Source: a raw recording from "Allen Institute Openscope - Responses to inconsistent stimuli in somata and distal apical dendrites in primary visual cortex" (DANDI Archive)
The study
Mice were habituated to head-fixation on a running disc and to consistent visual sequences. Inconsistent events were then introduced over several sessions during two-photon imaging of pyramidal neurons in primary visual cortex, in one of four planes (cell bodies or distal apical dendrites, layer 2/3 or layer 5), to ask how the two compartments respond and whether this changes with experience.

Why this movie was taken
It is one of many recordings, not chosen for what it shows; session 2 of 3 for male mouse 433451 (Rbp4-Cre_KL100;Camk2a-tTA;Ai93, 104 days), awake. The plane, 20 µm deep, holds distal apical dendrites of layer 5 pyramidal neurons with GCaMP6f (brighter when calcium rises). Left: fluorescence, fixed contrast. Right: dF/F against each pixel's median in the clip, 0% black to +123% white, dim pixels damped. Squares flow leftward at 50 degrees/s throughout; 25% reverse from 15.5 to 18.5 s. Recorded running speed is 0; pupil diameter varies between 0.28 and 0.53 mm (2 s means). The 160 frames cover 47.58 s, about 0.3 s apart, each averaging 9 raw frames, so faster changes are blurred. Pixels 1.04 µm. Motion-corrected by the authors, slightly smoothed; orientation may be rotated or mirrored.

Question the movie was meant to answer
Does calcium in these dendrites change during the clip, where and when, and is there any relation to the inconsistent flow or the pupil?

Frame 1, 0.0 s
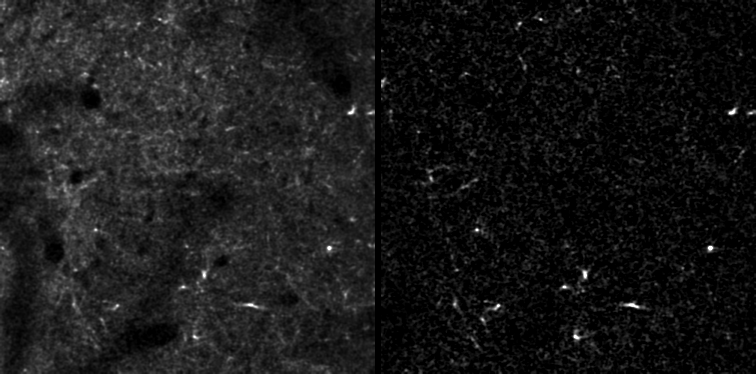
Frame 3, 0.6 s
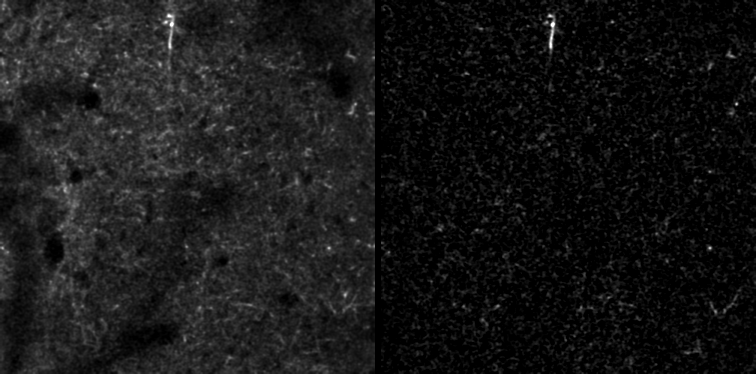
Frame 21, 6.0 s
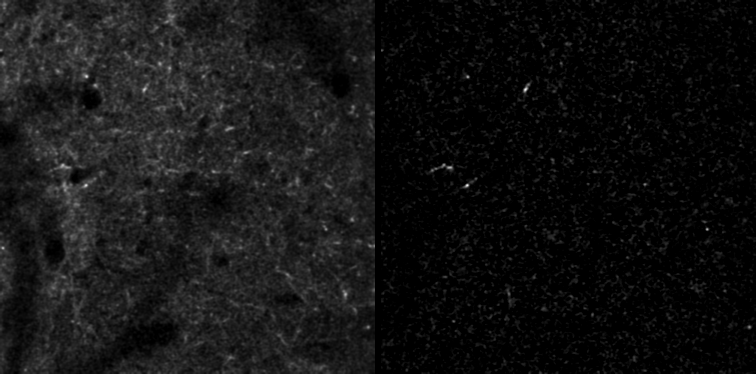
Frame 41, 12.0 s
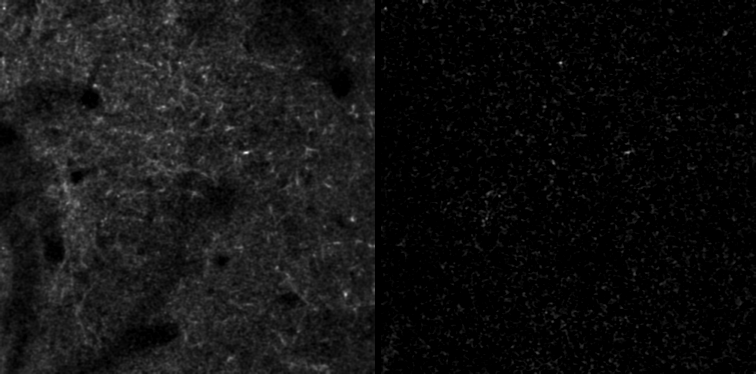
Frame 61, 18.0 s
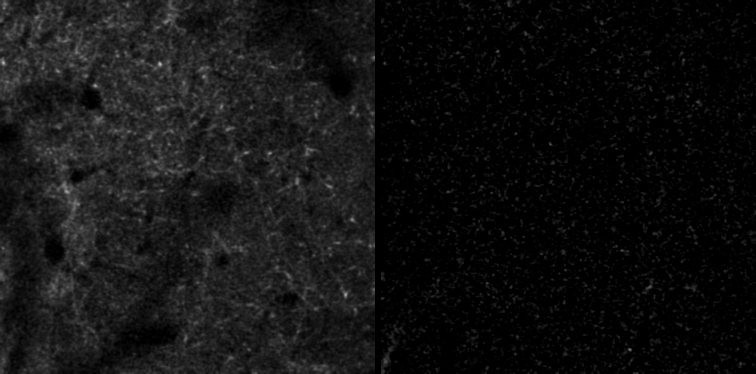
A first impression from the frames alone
The wide set may recruit its subgroups in a fixed order, with the arch-hook-spots group late. Seen: at the reversal, one set rises at 15.6-15.9 s and the arch, hook and two spots follow at 16.2 s. At 26.6 s many wide-set members are already bright. One of the two spots is still small and the other is not evident, and both are strong one step later at 26.9 s. That group then outlasts most thin branches. At 32.6 s much of the wide set returns without the strong late group. At 0.0 s both are present, but their order cannot be known. Inference: the two groups probably belong to different tufts that a shared drive recruits in sequence, with the second step failing in some events. If so, the reversal burst would be a replay of an intrinsic sequence rather than a flow-specific pattern.

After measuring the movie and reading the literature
Dendrite groups flash together; fixed order unproven
Four bright dendrite pieces in a mouse's visual cortex lit up together in four of four large bursts, probably because they belong to one neuron; twice they followed a wider set, but two cases cannot show a fixed order, and an earlier recording did not clearly repeat it.

The test this claim most needs, onset lags in unaveraged frames across the session, could not be run. The clip gives two events in which order can be read, both in the claimed direction.

Layer 5 neurons send tufts into layer 1, where a shallow plane cuts each into scattered pieces. The arch, hook and two spots rose together in 4 of 4 large bursts, three here and one in the same field three days earlier. V1 layer 5 tuft branches of one neuron correlate at about 0.92 (PMC6974354), so one neuron is the natural inference, untested here. The correlation (0.94, 0.93) rests on those bursts and drops to 0.35 and 0.27 without them.

At the reversal the lag is real: the wide set is bright at 15.6 s, the arch group emerges at 15.9 s and peaks at 16.2 s. At 26.6 s it is weaker. Both spots, called small and not evident, were already 71-78% up, within the wide-set range, and kept climbing. A longer burst explains much of this; a lead by subset B depends on the assumed decay. Five other pieces rose as late or later. At 32.6 s only part of the wide set returned. At 0 s order is unknowable.

The wide set is itself two subsets that separate: B without most of A at 0 s and 32.6 s, A outlasting B at the reversal. Two independent units would agree in order half the time; across six movies, pairs with two ordered events agreed in 87 of 170, though in this movie alone in 22 of 28, from shared bursts.

In the earlier session A fires with little from the arch group, and the arch group later fires strongly with mostly other processes. Against my reading, two ROIs listed with the wide set rose in that same frame and relatively faster; their footprints match only partly, so they may be another process. B could also have been out of plane.

Could processing have produced this? Averaging nine frames (0.3 s) can turn differences in burst size or length into apparent lags at 26.6 s, and hides shorter ones. It does not create the reversal lag. The excerpt removes the onset at 0 s and limits the count to two. One optical plane splits each tuft into pieces; motion is negligible.

The source papers do not report order in the passages read. Sequences persisting over days are known for V1 layer 2/3 somata (PMC8376248).

Conclusion: group co-firing of a known kind, with variable partners. A fixed sequence, and hence replay, is not supported but not excluded.

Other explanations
1. Fixed recruitment order, a replayed intrinsic sequence (first reader). For: 2 of 2 events; 22 of 28 pairs in this movie; possible sub-frame lead of w_72 in the Gabor burst. Against: 87 of 170 pairs overall; unequal lags; A and B also fire without the arch group. Not excluded; about 10%.

2. Near-simultaneous onset, with a longer, larger burst in the arch group. For 26.6 s: first-bin rise within the wide-set range; a rectangular-drive fit gives arch group t0 0.06-0.12 s, A -0.03 to 0.09, B -0.18 to -0.06. With decay fixed at 0.28 s the arch group gives 0.00-0.09 and B -0.21 to 0.18, though the fits worsen (chi2 4.5 and 5.6). Against: with the better-fitting decay, B leads. It cannot explain the reversal, where the arch group is near baseline at frame 53. About 50% as a contributor at 26.6 s; about 5% as the whole explanation.

3. Reversal-specific drive. For: the wide set rises within the first frame after 15.5 s. Against: B and the arch group are brighter at 0 s and all groups at 26.6 s, with no reversal. One reversal; cannot tell.

4. Arousal. Pupil goes from 0.28 mm (20-22 s) to 0.42 mm (28-30 s) around the 26.6 s burst, and from 0.33 to 0.50 mm (34-40 s) around the Gabor burst. It could time bursts, not order; 2 bursts, untested.

5. Motion, focus or display. Shifts at most 0.3 px; under 5% for the signals, but display thresholding explains the 'not evident' spot.

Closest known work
Nearest: PMC6974354 (opened, passages): in V1 layer 5, apical tuft branches of one neuron have widespread, highly correlated calcium transients (r 0.92). Same: our four segments co-fire in 4 of 4 large bursts. Differs: sparse labelling, known morphology, 120 Hz; no order between neurons. Left as new: only an unproven order between groups.

PMC8376248 (opened, passages): V1 layer 2/3 ensembles in spontaneous and evoked activity, stable for weeks; seqNMF sequences persist across days. Same idea as the replay reading. Differs: somata, layer 2/3, long recordings.

PMC10192216 (opened, passages): dataset paper, no order analysis.

PMC10860604 (opened, passages): mean counter-flow responses, no order analysis.

PMC11677229 (abstract only): tuft-wide calcium spikes in layer 5 barrel cortex tracked through learning.

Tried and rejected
- Motion: at most 0.3 px.
- Wide set as one unit: splits into A and B. B was 11 ROIs in a check and 6 in checks (w_72 and w_72_255 only in the larger list).
- Frame 118 as a third arch-group event (group z 6.7): not clean, arch 28%.
- Gabor frame 88: arch group weak (27, 22, 36, 57%) while many ROIs rise weakly; not used.
- Sub-frame fits depend on assumed decay; the reversal fits are poor for A and C (chi2 6).
- Pair-order test: pairs not independent; tied onsets far outnumber ordered ones (365 tied joint events in the main movie).
- Stagger in bursts of all six movies: several components merge separate bursts within 2 s, so only a rough guide.
- Unaveraged frames and full session: not available.

